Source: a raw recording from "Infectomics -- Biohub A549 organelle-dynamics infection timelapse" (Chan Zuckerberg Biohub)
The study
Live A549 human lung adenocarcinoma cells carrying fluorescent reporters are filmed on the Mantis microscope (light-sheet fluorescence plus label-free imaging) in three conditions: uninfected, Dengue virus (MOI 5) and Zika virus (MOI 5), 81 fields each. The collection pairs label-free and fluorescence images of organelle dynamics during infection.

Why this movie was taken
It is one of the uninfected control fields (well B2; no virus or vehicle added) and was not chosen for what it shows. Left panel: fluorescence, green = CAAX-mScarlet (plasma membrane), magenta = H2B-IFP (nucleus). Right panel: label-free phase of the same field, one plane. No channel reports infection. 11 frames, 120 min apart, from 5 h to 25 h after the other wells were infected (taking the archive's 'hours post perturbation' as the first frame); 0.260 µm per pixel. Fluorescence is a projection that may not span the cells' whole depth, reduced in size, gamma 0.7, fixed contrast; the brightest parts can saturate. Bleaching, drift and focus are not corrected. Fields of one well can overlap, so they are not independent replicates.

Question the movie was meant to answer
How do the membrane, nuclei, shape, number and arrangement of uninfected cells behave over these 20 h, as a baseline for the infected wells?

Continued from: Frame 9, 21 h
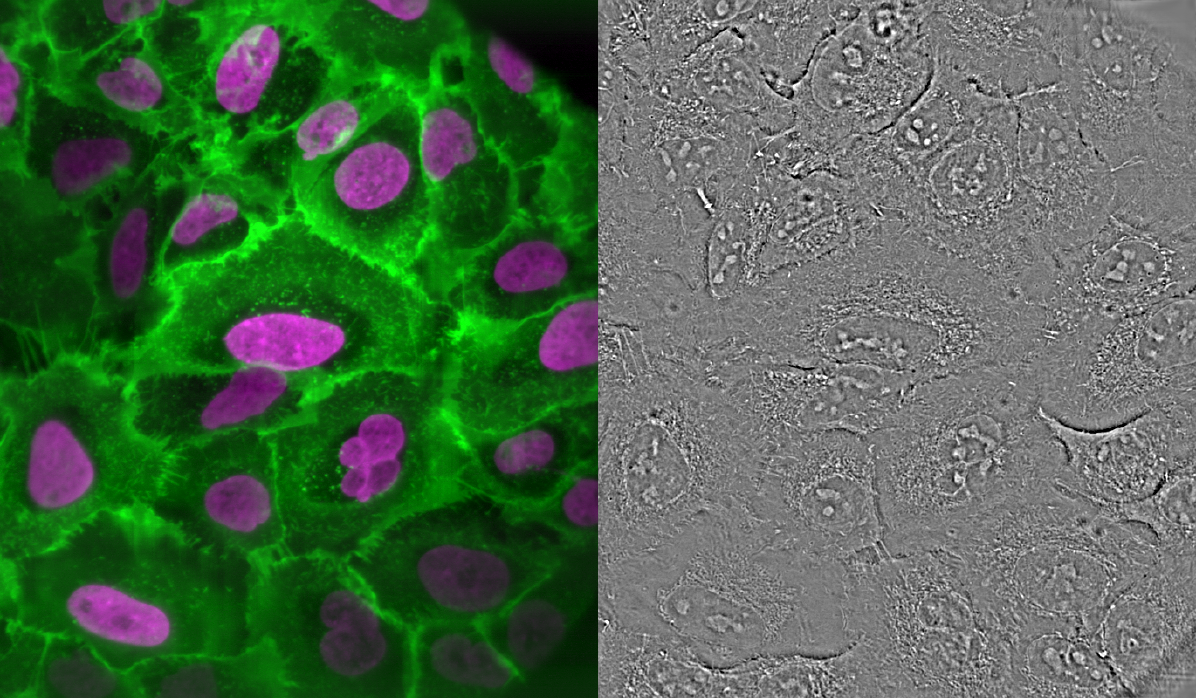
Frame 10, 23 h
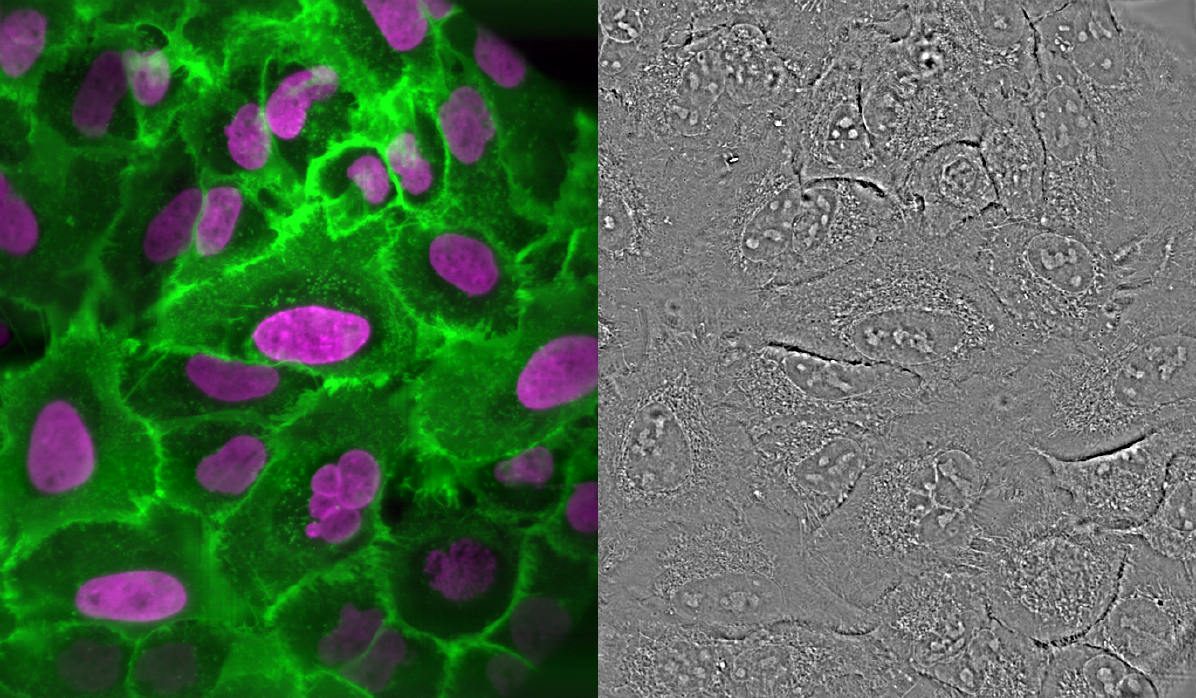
Cells keep dividing as the sheet fills, now including the compact island. Its left cell has probably divided since 21 h: a new CAAX seam runs between two dim, ragged nuclei where one large, bilobed nucleus lay. The island cell next to it is in mitosis. Its nucleus, the largest in the island at 21 h, has become a ragged, clumped H2B mass, its nucleoli are no longer distinct in phase, and its outline has rounded, consistent with late prophase or prometaphase. Neighbours in the island are therefore dividing within hours of each other, as members of a young clone might.

The upper oval-nucleus cell has probably completed mitosis too: in its place lie two small, indented nuclei of similar H2B brightness, in compact cells joined along a CAAX-rich seam. Its right-hand neighbour has moved into much of the vacated ground, extending a spiky margin, so the sheet appears to rearrange around rounding cells.

The right-edge sisters keep their faint H2B thread. The nucleus below the long-nucleus cell has turned and curved to follow their shared border, perhaps under cytoskeletal load. The multilobed nucleus shows more distinct lobes, yet its cell remains spread, arguing against apoptosis.

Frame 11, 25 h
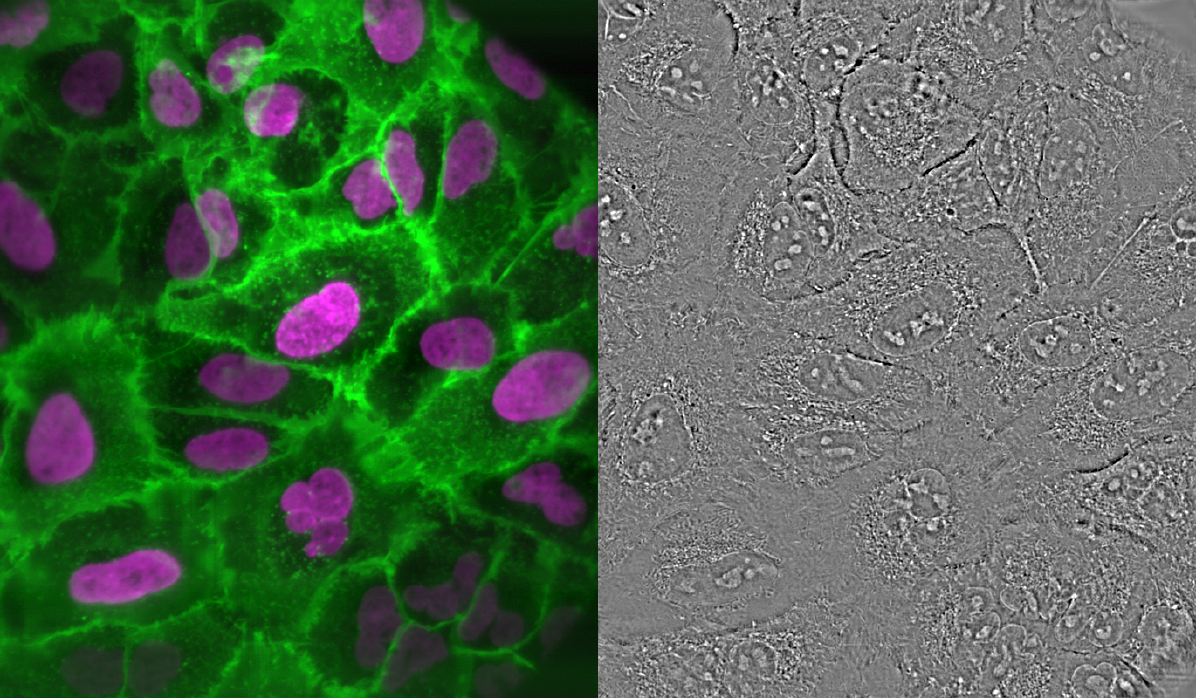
The island's mitotic cell has probably divided: its clumped chromosomes have given way to two dim nuclei, each a chain of small lobes, on either side of a new CAAX seam, with nucleoli in phase. With the pair its left neighbour made by 23 h, two island cells have become four. Fresh daughters here thus have the lobed nuclei the island showed at 5 h, so those too could have been early G1.

The right-edge sisters' nuclei, if these are the same two, now touch, with no thread resolved and no membrane visible between them. The sisters may have merged into one binucleate cell, a known outcome when chromatin blocks abscission (PMC8699595), but overlap is not excluded.

The small-nucleus pair near the top has stayed joined while its thick, CAAX-rich rim thinned and its nuclei enlarged, supporting sisters respreading. The long-nucleus cell has drawn in its margins, and its nucleus has shortened, tilted and become notched and more granular. Its nucleoli persist, so changing cytoskeletal load is likelier than mitosis, though early condensation is possible. The curved nucleus below has rounded out again.

The multilobed nucleus remains in a spread cell. Over 20 h, uninfected cells here turned from scattered to a nearly closed, still motile sheet through division, migration and spreading, with no clear death; even abnormal nuclei cannot by themselves indicate infection.

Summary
A549 cells crawl and spread by remodelling their adhesions and plasma membrane, then round up to divide and respread. At 5 h they were scattered, with rough, CAAX-rich surfaces and free margins. From 7 to 15 h they spread thin lamellae into open substrate, left probable retraction fibres, and made and broke contacts. Divisions fell between frames by 9 h, where one sister pair kept an H2B thread between its nuclei until 23 h, and by 15 h. Mitosis was seen directly at 17 h, with condensed H2B in two rounded cells; by 19 h probable daughters with small, irregular nuclei stood in their places. Further divisions followed near the top by 23 h and in the compact island, where one cell had probably divided by 23 h and a second was in mitosis then and had probably divided by 25 h. As space filled, CAAX signal marked mainly borders between neighbours. By 25 h the sheet was nearly closed yet still rearranging, with several nuclear deformations having reversed and no clear death.

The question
The movie gives a clear qualitative baseline but only a partial quantitative one. Membranes change from rough free margins to CAAX-rich borders (5, 11, 21 h), while interphase nuclei bend, notch and recover (15–25 h). Visible nuclei, including those cut by the edge, rise from 14 to about 33 (5, 25 h). About nine divisions can be inferred within the field, roughly half of that rise; the rest is probably immigration and missed divisions. Cells go from scattered to nearly confluent, while contacts remain exchangeable (13–15 h). The two-hour interval hides most mitoses and blurs identities; H2B dimming may be bleaching or focus. One control field cannot show variability or any virus effect.

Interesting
1. Two sisters stayed linked by an H2B thread from 9 to 23 h, stretched to about 15 µm at 15 h; it is reduced to a stub at 17 h, when the nuclei lay close. At 25 h two nuclei there touched with no border between them. This is probably a chromatin bridge that held up final separation, perhaps ending in a binucleate cell. High confidence in the thread, low in the ending, and H2B can also sit at the intercellular bridge without DNA (PMC6912571). Test with a DNA dye, midbody and lamin markers, full-depth stacks and 10-minute imaging.

2. The island's lobed nuclei at 5 h grew larger and some became smoother by 15–21 h; then two of its cells divided and gave lobed daughters. The island is therefore probably a clone whose lobed nuclei can be early G1, against my faulty-division reading, although two nuclei stayed bilobed into late interphase. Moderate confidence; test with lineage tracking and a FUCCI cell-cycle reporter.

3. The multilobed nucleus kept separate lobes from 13 to 25 h in a spread, motile cell, far longer than fresh daughters seem to need to smooth. Persistence is clear; its origin in a faulty mitosis is a guess. It could be polyploid and might be mistaken for virus damage; lobed nuclei also occur in other uninfected fields of this well. Test with DNA content, lamin staining, a caspase reporter and longer tracking.

